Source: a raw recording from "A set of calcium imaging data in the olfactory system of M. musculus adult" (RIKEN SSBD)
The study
Two-photon GCaMP imaging in living adult mice, comparing activity during nasal airflow (natural breathing, artificial sniffing or continuous flow) and during odors at several dilutions, in sensory neurons, their axon terminals in glomeruli, and mitral/tufted cells.

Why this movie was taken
It is one trial of a series pairing guaiacol 1:1000 or acetophenone 1:100 with periodic or continuous airflow. This one is acetophenone 1:100 with periodic airflow, one artificial sniff per 0.6 s (odor, dilution and airflow inferred from file labels). The signal is thought to come from mitral/tufted cell dendrites in glomeruli (inferred); GCaMP variant not recorded. Both panels show the same 509 x 24 µm strip, 0.66 µm per pixel, enlarged 3x. Top: gray fluorescence, lightly smoothed. Bottom: dF/F against the 47-52 s mean, 4 µm blur: black no change, red +30%, yellow +80%, white +150% or more, blue -25%, cyan -50%. 207 frames, 0.106 s apart, each the mean of 3 scans, covering 47.0-68.8 s of a 76 s recording. Stimulus times are not recorded; odor onset near 54 s is inferred from sampled trials. No motion or bleaching correction; detector offset not subtracted.

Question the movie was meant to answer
Does fluorescence along the strip change with sniff cycles and around the inferred odor time, and if so where, when and in which direction?

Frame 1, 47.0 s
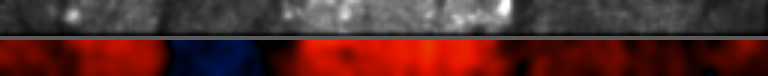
The strip most likely crosses several olfactory bulb glomeruli, where axons of sensory neurons sharing one receptor type excite the apical dendrites of mitral and tufted cells. GCaMP, probably in those dendrites, reports calcium entering with depolarization and spiking. Periglomerular and short-axon cells inhibit the same circuit, so neighbouring glomeruli can be driven or suppressed differently. In other work, sensory neurons also respond to the mechanical force of airflow, and airflow alone makes bulb output neurons oscillate in a glomerulus-specific way (PMC12506969). Here artificial sniffs every 0.6 s should set that rhythm, and acetophenone, expected near 54 s, tests whether odor changes its strength, sign or timing.

Before the expected odor, the dendrites are already in unequal states. A broad central territory about 140 µm wide, wide enough for one large glomerulus or two, is the brightest and sits roughly 25-30% above its own 47-52 s mean. A territory toward one end is also raised, while the dim, roughly 60 µm territory between them is slightly below its mean; the opposite end is only weakly raised. The sharp borders suggest separate glomerular units, perhaps caught at different points of an airflow-locked cycle. One frame cannot separate that from spontaneous activity.

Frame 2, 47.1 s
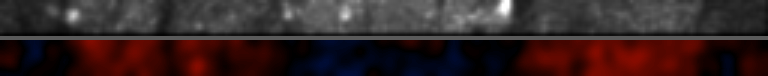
The central tufts have lost their raised calcium within about 0.1 s, while their neighbours change differently. In the broad central territory, GCaMP fell from 25-30% above its mean to about the mean. The narrow, formerly dim territory beside it rose from just below to about 7% above its mean, and the broad territory on the centre's other side held near 10% above. The raised territory beyond the narrow one fell with the centre, to about 10% above.

If this is calcium, drive to the central and outer mitral/tufted tufts has probably lapsed while the others are still being driven, as expected if each follows a different phase of the sniff. Lateral inhibition by short-axon or periglomerular cells could sharpen the differences. The fall is fast for the slower GCaMP variants. The bright spots stay in place, arguing against sideways slip, but axial brain movement remains possible. Recurrence every 0.6 s would support airflow pacing.

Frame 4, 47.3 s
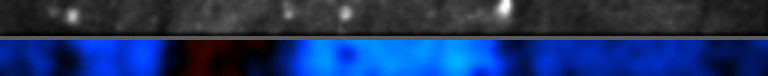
The glomerular territories are now emptying of calcium in sequence, more like staggered phases of one cycle than a see-saw. The broad central tufts lead, sinking to roughly 35-40% below their mean. The two outer territories, raised a moment ago, follow to about 15-25% below. The narrow, roughly 70 µm territory next to the centre lags: its GCaMP signal peaks near 47.2 s, while its neighbours are already falling, and is only now back at its mean.

Drive from the sensory axons has probably lapsed between sniffs, with each receptor type's glomerulus following at its own delay. Because the reference mean includes peaks, these negative values need not mean inhibition below rest. The shared decline weakens my earlier suggestion that lateral inhibition sets the alternation, though it could shape the delays. The compact bright spots barely dim while the surrounding neuropil does, which makes axial movement less likely.

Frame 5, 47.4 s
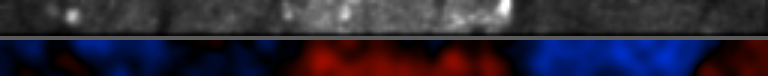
The central tufts have been driven again: within one frame their GCaMP signal grows by about two thirds, from roughly 35% below the mean to about 10% above. The rise begins about 0.4 s after they were last high, so a peak in the next frame or two would fit the 0.6 s sniff. A near-synchronous volley from the sensory axons, opening calcium channels and NMDA receptors in the mitral/tufted dendrites, is the likely cause. The rise is uneven along one edge, so the territory may hold two glomeruli or tufts recruited unequally.

The two adjacent territories do not join in: the narrow one slips just below its mean, and the broad one stays about 15% low. More distant dendrites do, because the outer territory beyond the narrow one climbs from over 20% below to about 5% below, and the strip's far end beyond the broad territory also rises. The units recruited with the centre are therefore not its nearest neighbours, which fits separate sensory inputs and argues against brain movement shared along the strip.

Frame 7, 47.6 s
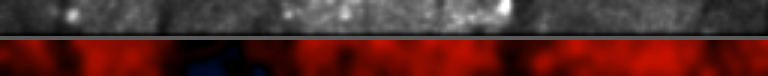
The glomeruli are being recruited one after another within the sniff. The central tufts peak first, near 47.5 s at about 40% above their mean, then drop to about 15-20%. The outer territory beyond the narrow one crosses its mean by 47.5 s and holds near 20%. The broad territory on the centre's opposite side climbs more slowly, from about 15% below to about 20% above as the centre falls. The narrow territory barely moves, staying within a few percent of its mean, so its place in this cycle cannot be read.

The broad neighbour I described as not joining in was simply later. The central peak returns roughly 0.5-0.6 s after the first, which fits airflow pacing, though two cycles are few. Receptor-specific delays in sensory drive probably set the order, with local inhibition perhaps ending the central burst. Even so, that drop is fast for GCaMP. The centre's near-uniform peak weakens my suggestion of two unequally recruited units.

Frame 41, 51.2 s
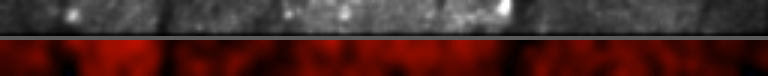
The glomeruli are still locked to the same repeating sequence after about six sniffs, so airflow alone appears to hold these dendrites in a stable 0.60 s rhythm before the expected odor. In trials of this strip under continuous airflow, that rhythm is virtually absent, which supports the sniff pulses as its source. The central tufts end about 15% above their mean, as at 47.6 s, and in the latest cycle they swing from about 35% below at 50.9 s to roughly 40% above at 51.1 s, a range close to the earlier one. Neither steady adaptation nor a build-up of calcium is evident.

The outer territory beyond the narrow one peaks with or just after the centre, the broad opposite one about 0.1 s later, and the narrow one last, about 0.2 s after the centre, with a modulation of only about 5%. The central GCaMP signal climbs in about 0.2 s and falls over 0.3-0.4 s, which suggests a brief volley followed by calcium clearance and indicator decay; the fall need not require active inhibition, as I suggested. The narrow territory is low while the centre fires, so either slower receptor drive or release from lateral inhibition could explain its lag. Small differences from 47.6 s probably reflect when each sniff was sampled.

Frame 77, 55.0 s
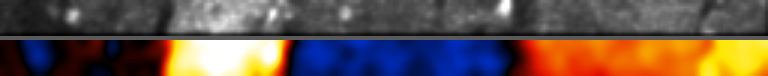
Acetophenone has probably arrived with the sniff at about 54.5 s, because glomeruli that shared similar modest airflow rhythms now respond very unequally. The narrow territory, previously last, leads: its GCaMP signal jumps from slightly below its mean to about 105% above within one frame, reaches about 150% by 54.6 s and stays near that at 55.0 s. Strong odor drive onto its mitral/tufted tufts, perhaps amplified by external tufted cells, would explain this speed and persistence. A compact process or cell body at its central border joins 0.2-0.3 s later.

The opposite broad territory roughly doubles and the far end exceeds 150%, but both have fallen well below those peaks by 55.0 s; the strip's other edge and the outer territory rise about 50-65%, and the outer one returns to its mean. The centre gets only a brief rise to about 20%, half its airflow-only peak, then settles about 15% below by 54.8 s. Odor-recruited inhibition could be cutting it short, though it dipped lower between airflow-only sniffs.

The narrow territory's earlier lag was therefore not a fixed delay, and it now fires while the centre is rising, which weakens the release-from-inhibition idea.

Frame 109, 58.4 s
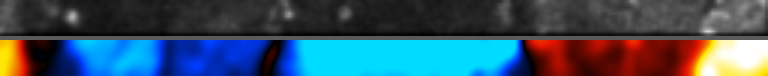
Prolonged acetophenone has split the glomeruli into silenced and still-pulsing groups. The central tufts sank over the first two sniffs and, from about 56 s, stay at least 50% below their mean through whole sniffs, deeper than their roughly 35% airflow-only troughs, so my earlier reservation about odor-related suppression no longer holds. The outer territory stays about 40% low. The narrow territory decayed through its mean near 57 s to about 20% below, with almost no sniff rhythm.

Airflow has not failed: the opposite broad territory still pulses, although its peaks have shrunk sniff by sniff from about 120% to 50%, with troughs near 15% below. The far end still swings from about 40% to 140%, peaking roughly 0.1 s later, and the strip's other edge reaches about 100%.

Loss of sensory drive or lateral inhibition through short-axon and periglomerular cells could silence the centre. Elsewhere, suppressed mitral/tufted calcium nearly always came with reduced glutamate input (PMC8059884), which favours lost drive. Receptor adaptation or presynaptic inhibition of the axon terminals probably helped end the narrow burst and shrink the broad one. Compact bright spots inside and beside the centre have dimmed with it while those elsewhere persist, which, with the pulsing neighbours, argues against bleaching or axial drift.

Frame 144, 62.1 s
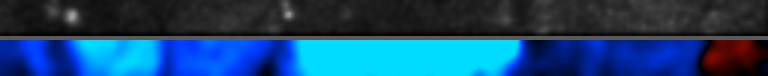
Acetophenone has probably just been withdrawn, because the glomeruli that kept pulsing through it lose their responses together after about ten odor sniffs. The sniff at 60.1-60.2 s still lifts the strip's other edge to about 100%, the far end to about 140% and the broad territory to about 35%. At the next sniff, near 60.8 s, none responds: the edge sinks to about 15% below its mean, the far end falls to about 20% and on to near its mean, and the broad territory dips to about 35% below. Responses in other trials of this strip also start falling near 60.5 s, including under continuous airflow, as a scheduled odor offset would require; adaptation would not stop several glomeruli in one sniff.

Airflow continues, because the broad territory soon follows each sniff again, weakly, from about 25% below to about 5-10% above. The far end keeps only a faint rhythm, highest about 0.3 s after the broad territory, so its 0.1 s offset during odor was not fixed.

The silenced glomeruli do not recover with odor removal: the narrow territory has sunk to about 30% below, the outer stays near 45% low, and the centre remains at least 50% low. Compact spots inside and beside the centre have nearly vanished while others persist, which favours local calcium loss over bleaching. Slow recovery of sensory neurons or lingering inhibition could hold them silent.

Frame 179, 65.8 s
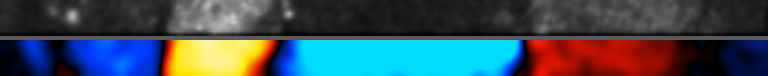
The narrow territory's mitral/tufted tufts have woken from silence and now fire in bursts with each sniff. The bursts grew from sniff to sniff, from about 10% below the mean near 62.9 s to about 15%, 40%, 65%, 85% and now 100% above, each rising within 0.2 s of a trough 15-25% below. This exceeds their airflow-only rhythm of about 5%, and they now lead the opposite broad territory by nearly 0.1 s instead of firing last. With odor delivery probably over since about 60.5 s, a guess is that their sensory neurons, driven into adaptation or depolarization block by acetophenone, respond again to residual odor as it washes out. Rebound from inhibition is an alternative. In the same odor's trial under continuous airflow, no such bursts follow the odor, so the sniff pulses seem necessary.

Recovery is selective. The broad territory peaks at 20-30%, much as before the odor, and the outer territory now pulses weakly between about 40% and 25% below its mean. The centre stays at least 50% low throughout, so its suppression outlasts the narrow glomerulus's silence. The far end still peaks weakly, about 0.3 s after the broad territory, supporting its delayed phase.

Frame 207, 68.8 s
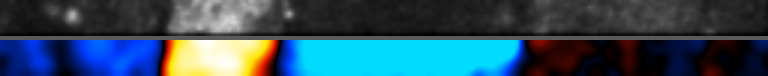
The narrow territory's mitral/tufted tufts have gained a little more strength and are levelling off after several more sniffs. Their GCaMP peaks have grown from about 100% to about 130% above the mean, with little further gain over the last three sniffs, and the troughs have risen from near the mean to about 10% above, so calcium no longer clears fully between volleys. The persistence weakens my rebound idea, since a rebound should fade. Continuing recovery of the sensory neurons or their terminals from adaptation fits better, perhaps with residual acetophenone still adding drive.

The outer territory is recovering too: its pulses now run from about 35-40% below to 10-20% below its mean, about half its airflow-only swing. The opposite broad territory swings from about 25% low to 10-20% high. It still rises slightly later than the narrow one, though their latest peaks fall in the same frame. The far end peaks weakly about 0.3 s after them.

The centre remains at least 50% low throughout, with no detectable sniff rhythm. It was equally silent while the narrow glomerulus was quiet, so inhibition from that neighbour alone probably cannot explain it; lost sensory drive or wider lateral inhibition could. Airflow thus paces these glomeruli, while the odor probably reassigns their strength, sign and timing, for seconds after it ends.

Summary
The strip probably crosses several olfactory bulb glomeruli, where sensory axons drive mitral/tufted dendrites and local interneurons inhibit the same circuit. From 47 to about 54 s, airflow alone paced dendritic calcium. The central tufts swung from about 35% below to 40% above their mean every 0.60 s, and neighbouring glomeruli followed at their own delays, the narrow one last and weakest.

Near 54.5 s, probably when acetophenone arrived, the narrow glomerulus jumped to about 150%, while the centre rose briefly and then sank to at least 50% low from about 56 s to the end. The narrow burst decayed to its mean by about 57 s, then into near-silence until about 63 s. The opposite broad territory, the far end and the strip's other edge kept pulsing for ten sniffs, the broad one shrinking steadily, and lost their odor responses together after 60.2 s, probably at odor offset. Airflow pulses then returned in the broad territory. From about 63 s the narrow glomerulus fired once per sniff, growing to about 130%, and the outer territory partly recovered. Adaptation and its recovery in the sensory neurons, plus inhibition within the bulb, are plausible causes, but neither was measured.

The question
Yes for the sniff rhythm, and probably yes for the odor. Calcium follows the sniff cycle before the expected odor: the centre is high at 47.0 s, low at 47.3 s and rising at 47.4 s, with the same range near 51 s. In trials of this strip under continuous airflow, that rhythm is virtually absent before odor. Around 54.5 s the change depends on place. The narrow territory rises strongly and then falls silent, the broad territory, far end and edge pulse more strongly until about 60.5 s, and the centre is suppressed.

The stimulus times are inferred, and there is no odor-free trial, so attribution to acetophenone is probable, not proven. Changes starting near 54.5 and 60.5 s in five trials of this strip, with the centre still pulsing through most of two guaiacol trials, support it. Local selectivity argues against movement or bleaching as the main cause.

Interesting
1. The narrow glomerulus goes from burst to silence to growing sniff-locked bursts that start about 2.5 s after the probable odor offset. Its sensory neurons may enter adaptation or depolarization block, then recover as odor clears. I am confident of the sequence but not of the cause. The continuous-airflow acetophenone trial shows a burst and silence but no later bursts, so sniff pulses seem needed. Imaging axon terminals with a photoionization detector, across dilutions, would test it: weaker odor should shorten the silence.

2. The centre's suppression outlasts the odor by over 8 s and persists whether the narrow neighbour is silent or bursting. That points to lost sensory drive or wider lateral inhibition rather than that neighbour alone. Under continuous airflow, acetophenone first excites the centre strongly and then suppresses it, which suggests its own sensory input adapts; suppressed mitral/tufted calcium elsewhere nearly always accompanies reduced glutamate input (PMC8059884). I am fairly sure of the dissociation, though an indicator floor could hide changes. Terminal imaging, local GABA receptor block and longer recordings would separate these.

3. Timing is not fixed to a glomerulus. The narrow territory fires last under airflow but leads at odor onset (54.5 s) and late in the trial (65.8 s), perhaps because stronger drive reaches threshold sooner. I am moderately sure, given 0.1 s sampling. Faster imaging across concentrations, aligned to recorded sniff phase, would test whether latency tracks drive.

